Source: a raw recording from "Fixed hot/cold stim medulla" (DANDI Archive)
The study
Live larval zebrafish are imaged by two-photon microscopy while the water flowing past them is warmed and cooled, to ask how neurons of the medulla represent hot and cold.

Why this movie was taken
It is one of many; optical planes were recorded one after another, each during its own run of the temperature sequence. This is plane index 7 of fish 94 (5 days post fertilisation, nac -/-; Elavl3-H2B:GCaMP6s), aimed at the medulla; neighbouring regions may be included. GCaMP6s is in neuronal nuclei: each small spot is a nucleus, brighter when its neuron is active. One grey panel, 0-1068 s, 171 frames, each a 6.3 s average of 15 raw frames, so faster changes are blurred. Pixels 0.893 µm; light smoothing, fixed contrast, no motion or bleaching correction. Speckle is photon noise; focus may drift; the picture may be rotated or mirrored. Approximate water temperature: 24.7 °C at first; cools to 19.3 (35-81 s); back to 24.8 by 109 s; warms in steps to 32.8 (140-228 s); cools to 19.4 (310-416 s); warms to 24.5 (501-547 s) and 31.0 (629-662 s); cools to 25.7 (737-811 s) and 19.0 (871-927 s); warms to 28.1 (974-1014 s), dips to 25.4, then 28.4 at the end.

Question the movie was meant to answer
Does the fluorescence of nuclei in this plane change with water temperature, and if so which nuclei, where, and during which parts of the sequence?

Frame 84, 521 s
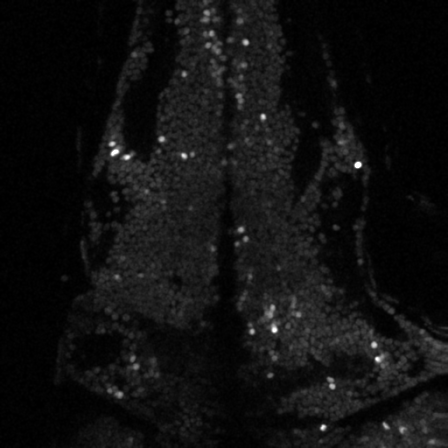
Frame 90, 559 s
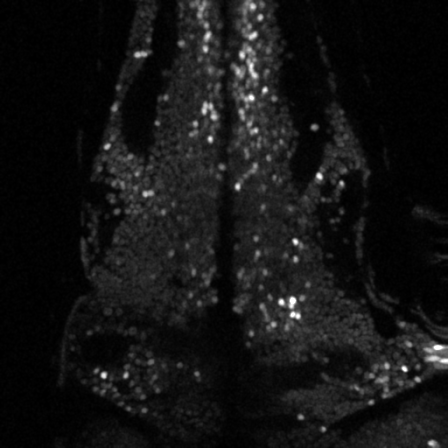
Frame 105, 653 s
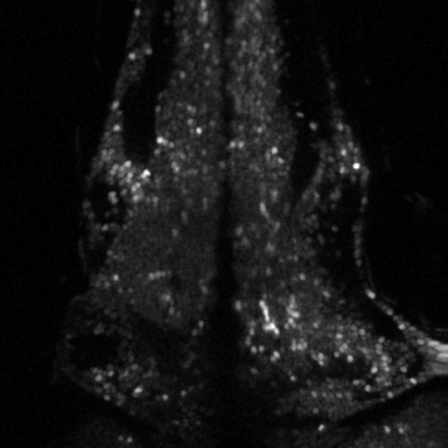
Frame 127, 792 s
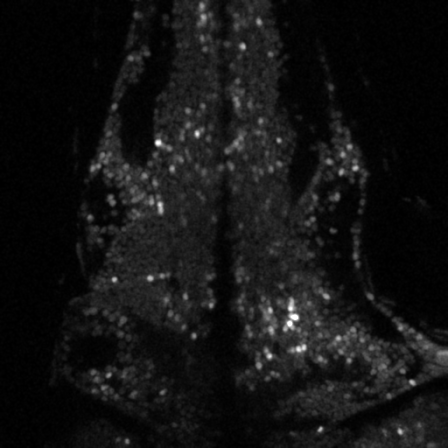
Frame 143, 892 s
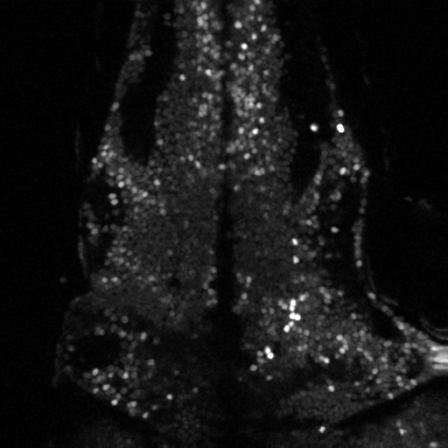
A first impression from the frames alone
A pair of neurons fires briefly at the start of warming, but only after the two long cold holds. Seen: the two nuclei are faint through the cold, light up at 515-534 s and again at 984-992 s at the same positions among the same dim neighbours, and fade while warming continues. They rise as almost every other nucleus dims, so a global optical change cannot explain them. In the sheets no such pair is evident at 88 or 107 s, during the first rewarming, when the water turned without a long cold hold. Inference: they may report the release from prolonged cold (for example post-inhibitory rebound after about 50-85 s of cold), not warming or a level near 20-22 °C alone. The first rewarming passed close to this depth but not exactly, so its absence is only suggestive. Established: rebound firing and warming-ON cells are both plausible in thermosensory circuits.

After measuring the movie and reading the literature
Two warming-activated neurons, not strictly cold-release neurons
Two hindbrain nuclei in one larval zebrafish flash early in both rewarmings that follow a long cold period, but one also fires in the rewarming without such a period and both brighten when water warms from 25 °C near the end, so a long cold hold is not required, although it may make the response larger.

What cannot be tested comes first: there is no z-stack, no raw-rate trace, no behaviour and no variation of cold-hold length, so cause is inference throughout.

The brightening is real. Two lateral nuclei rise in 2 of 2 rewarmings after long cold: A from 33 to 242 units and B from 30 to 215 between 503 and 528 s, then 245 and 193 at 986 s. The surrounding texture stays matched at 0.93-0.95 during the first rise, so focus did not make it. Averaging over 6.3 s blurs timing but could not place two spots twice at the same positions.

Exclusivity to long cold fails. In the first rewarming 1 of 2 cells fires: B reaches 138 at 94 s, between the frames the reader saw. Its near surround matches the late plane at 0.82, as well as in the later events, against 0.57 for the best displaced control. At 1056 s, on warming from 25.4 °C, 2 of 2 cells brighten about three-fold with good local match. A's position is also active in hot water.

Several measurements go against a plain warming account. A stays near baseline in the first rewarming although its surround matches at 0.67 and 0.77. Neither responds clearly at 629-665 s. B's identity in the hot plateaus is mostly unproven, and its position brightens at 924 s in cold water without proof that it is B. So a larger response after long cold is possible for A; a strict requirement for both is not.

The brevity is partly confounded, since the tissue shifts axially as water warms and neighbours light in sequence. Yet B dims while the plane is still matched at 0.90, so some decay is probably neural.

Elsewhere, cold-quiet nuclei with transients at both late rewarmings exceed a random-onset null in 3 of 5 movies, from 2 fish, but not in the main movie. Five nuclei in fish 72 plane 0 respond weakly in the first rewarming and strongly later, the better lead for cold history. Their plane is poorly matched in the first rewarming even with active nuclei masked, and the opposite selectivity also occurs.

The source paper was not found. The nearest paper opened reports ON transients in fly thermosensory neurons. What would be new is dependence on preceding cold in fish hindbrain, which these data suggest weakly and do not show. I rate the named pair as warming- or heat-activated cells with overstated selectivity, at about 60%.

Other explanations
Response enlarged by longer or deeper cold, without requiring it: for, A 52 at 94 s against 242-245, B 138 against 193-215, five nuclei in fish 72; against, unequal plane match, minimum temperature 0.5 °C or more higher in the first dip, different ramp rates. About 25%.
Strict cold-release / rebound cells, as the first reader proposed: against, B at 94 s, both at 1056 s. About 5%.
Level tuning at 20-23 °C: mostly quiet when cooled through that range (F/F0 1.0-2.3), but plane match there is only 0.57-0.80, so weakened, not excluded; does not explain 1056 s. About 4%.
Focus alone: excluded for the first rise by stable match of 0.93-0.95; probably shapes the decay. About 2%.
Movement-related firing: no behaviour recorded, cannot be tested. About 4%.

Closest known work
Nearest opened: PMC10624821 (passages), Drosophila second-order and lateral-horn neurons firing transient ON bursts at the onset of temperature change. Same: a transient early in a temperature change. Differs: fly, both directions, largely independent of baseline, fast steps of about 1 °C/s. 
PMC9946826 (passages): mouse cortical neurons responding to cooling and/or warming; no cold-hold test in the passages read. 
PMC4843090 (abstract in search only): insect thermosensory receptors and interneurons. 
Left as new: at most a possible effect of preceding cold on warming transients in fish hindbrain, unproven here.

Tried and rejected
Could the processing make it? Frames are 6.3 s averages with light smoothing and no motion correction: averaging blurs onset and duration (events span 2-6 frames) but cannot create co-localised brightenings at two times; uncorrected axial motion can hide responses and shorten them. Raw-rate traces and z-stacks are unavailable.
Rejected or corrected: (a) whole-frame shifts show lateral motion only. (b) Depth by nearest sweep frame put 88-101 s near, not on, the late-event plane. (c) Single-event counts equal pseudo-onsets (33, 11, 46 hits against 43-92). (d) My earlier "4 of 5 movies" used no null for that detector; with random onset pairs it is 3 of 5, and the main movie is not above chance. (e) Converse selectivity (first and third, not second) occurs in 15 of 47 main-movie cells and 3 of 7 in 241. (f) The 241 match was inflated by co-active neighbours; masking lowered it without settling the issue. (g) I had treated both cells as proven active in hot water; the surround test supports A, and B only at 779 s.

